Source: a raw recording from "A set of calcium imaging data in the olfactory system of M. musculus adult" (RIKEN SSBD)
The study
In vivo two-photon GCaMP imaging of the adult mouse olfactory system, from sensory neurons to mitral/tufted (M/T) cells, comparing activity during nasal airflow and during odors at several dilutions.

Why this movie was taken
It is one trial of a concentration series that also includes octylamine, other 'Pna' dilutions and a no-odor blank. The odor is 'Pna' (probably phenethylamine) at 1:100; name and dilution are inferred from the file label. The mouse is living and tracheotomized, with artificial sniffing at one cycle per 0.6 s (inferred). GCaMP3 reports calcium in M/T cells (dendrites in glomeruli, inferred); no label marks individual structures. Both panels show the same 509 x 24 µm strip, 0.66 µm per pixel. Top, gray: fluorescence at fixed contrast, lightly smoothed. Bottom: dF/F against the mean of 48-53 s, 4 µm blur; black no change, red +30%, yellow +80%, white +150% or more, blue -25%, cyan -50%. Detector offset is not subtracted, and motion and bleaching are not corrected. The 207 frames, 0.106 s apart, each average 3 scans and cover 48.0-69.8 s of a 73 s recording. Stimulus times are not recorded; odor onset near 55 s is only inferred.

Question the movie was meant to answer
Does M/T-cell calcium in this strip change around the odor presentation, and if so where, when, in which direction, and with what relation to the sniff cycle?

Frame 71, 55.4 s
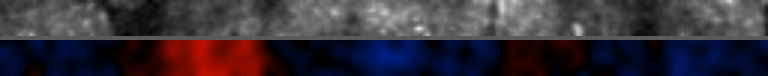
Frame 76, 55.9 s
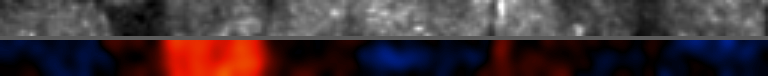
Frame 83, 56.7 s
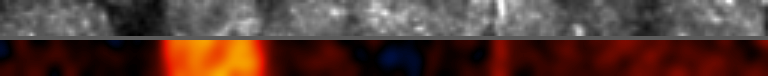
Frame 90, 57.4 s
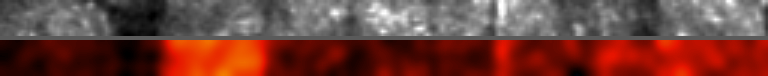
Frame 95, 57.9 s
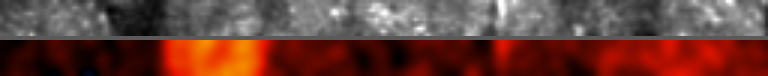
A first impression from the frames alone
Odor drive in the strong glomerulus leads the airflow rhythm, and the lead survives a one-third loss of amplitude. Frames and traces in the notes: before odor the patch's faint rhythm kept step with the ends. From 55.4 s its upstrokes come about 0.1 s before airflow-phase peaks elsewhere, and it still leads near 60.3-60.5 s although its peaks have fallen from 50% to about 36%. Established knowledge: stronger sensory drive usually shortens latency, and sniff phase can carry odor information. Inference: if latency depended only on current drive, the lead should shrink as the response declines; its persistence hints that phase and amplitude are partly independent. One displayed frame is about 0.1 s, so small shifts would be missed.

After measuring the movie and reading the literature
Odor-driven glomerulus fires early, slipping slightly later
In three of three trials with one odor, a patch of mouse olfactory bulb pulsed about 50 thousandths of a second earlier in each sniff than before the odor, while three neighbouring patches pulsed later; its early timing then slipped by 13-21 thousandths as the response faded.

What could not be tested comes first: no airflow or stimulus trace exists for these files, so phase is measured against a constant 0.600 s cycle, and no experiment here separates cause from coincidence. The generality test came out against a general rule.

Before odor, several glomeruli pulse faintly with each artificial sniff. When Pna arrives, one brightens strongly and pulses ahead of the rest. The lead is real: 88±3 ms relative to the left end in this movie, against -2±10 ms before odor. The patch advances in 3 of 3 Pna trials (-44, -50, -54 ms), and not in the one blank (+2) or the one octylamine trial (+3).

The reader compared it with other patches as if they were a fixed airflow clock. They are not: left is itself delayed by 43 ms, so about half the lead is retiming of the reference. Left, mid and far are delayed in 3 of 3 Pna trials; g3 is not in any.

Against the fixed clock, the driven glomerulus slips back as it declines: -53 to -32, -62 to -49 and -61 to -45 ms. The drift is clear in two trials and borderline in 1:900, where it does not follow amplitude (p=0.42). The upstroke moves by 9-23 ms, the peak by 2-13 ms. So the lead survives, as claimed, but is not constant.

Indicator saturation and decay, tested with assumed constants, shift a fixed-timing source slightly the other way, and correcting for them leaves the slip. Mixing with the pre-odor rhythm, motion and scan timing do not explain it. Averaging and smoothing treat all patches alike.

Evidence against my reading: of five octylamine-driven patches, only g3 moved later by more than 1 ms. One lost a quarter of its amplitude with no phase change, and the Pna patch itself moved earlier. The relative lead does not fall steadily. This favours the reader's weaker idea, that phase depends mostly on glomerulus and odor. A blank patch drifted by -3.3 ms/s, so slow drifts occur.

The best account remains ordinary: stronger drive brings activity forward, and for this glomerulus adaptation may delay it a little. Sirotin and colleagues reported both weaker and later mitral/tufted responses with adaptation, and amplitude-onset correlation is in PMC12236928. I hold the adaptation part at about one half. The source paper was not readable; its likely theme is phase coding. The neighbour delay is worth a look, but inhibition and weak late excitation are not separated.

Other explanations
1. Phase partly independent of amplitude (the reader's inference). For: a lead survives in 3 of 3 Pna trials; octylamine g5, left and mid hold phase within 2 ms, g5 while losing a quarter of its amplitude; across octylamine patches, 44% amplitude sits at -8 ms and 20% at -148 ms. Against: strong slips in Pna, in the 1:100 trial roughly in proportion (lead on the fixed clock down 45%, amplitude down 38%). The weak form (phase set mainly by glomerulus and odor) is likely, about 0.6, and does not exclude a small adaptation delay. The strict form for this glomerulus: about 0.1.
2. Indicator dynamics. Tested with assumed constants: wrong sign and too small; about 0.1 as the main cause. Real GCaMP3 constants are unknown here.
3. Mixing with the pre-odor rhythm. Subtracting that phasor leaves the slip (-66 to -39 ms). Rejected for a constant rhythm.
4. Changing airflow timing at odor delivery. Strong and left move in opposite directions and g3 hardly moves, so not the whole cause; a slow drift in sniff timing is not excluded without the airflow trace. The blank's left patch itself drifts -3.3±1.1 ms/s (p=0.02), so slow drift exists, here in the opposite direction.
5. Scan timing or motion: not supported.

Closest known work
Nearest: PMC4672005 (Sirotin et al. 2015, passages opened). Same: adaptation across sniffs lowers mitral/tufted amplitude and delays excitation, as dilution does; similar ms. Differs: unit spikes, no glomerular calcium and no airflow-rhythm reference. Left as new: nothing in principle; only this glomerulus, this odor and the retiming of neighbours.
PMC12236928 (preprint, passages opened): larger glomerular responses come earlier, pre- and postsynaptically; early glomeruli suppress later ones. Differs: awake, across glomeruli, onset latency.
PMC6597857 (passages opened): diverse inhalation-linked latencies under artificial inhalation. Differs: no within-trial adaptation test in the passages read.
PMC6325545 (passages opened): amplitude and latency depend on sniff duration.
PMC3610170: abstract only.
Iwata et al. 2017: not found, memory only.

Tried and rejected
Spline peak times: about 30 ms jitter from 106 ms sampling, no trend, which goes against a shift of the peak. Pre-odor phasor subtraction: slip remains. Dilution as a test of phase against amplitude: uninformative, since the patch responds alike at 1:100, 1:900 and 1:8100 (36, 38, 39%). Relative lead to left: does not fall steadily (103, 77, 81 ms in main; 91, 75, 87 in 1:900), which goes against a simple proportional slip. Octylamine as a generality test: came out against a general adaptation delay.

Processing: averaging 3 scans, smoothing and cropping delay or blur every patch alike, so they cannot make a lead in one patch that starts with odor; gamma decoding does not matter. Averaging does limit upstroke shape. Cannot be run here: raw 28 Hz scans, airflow trace, OSN recording, inhibition block.

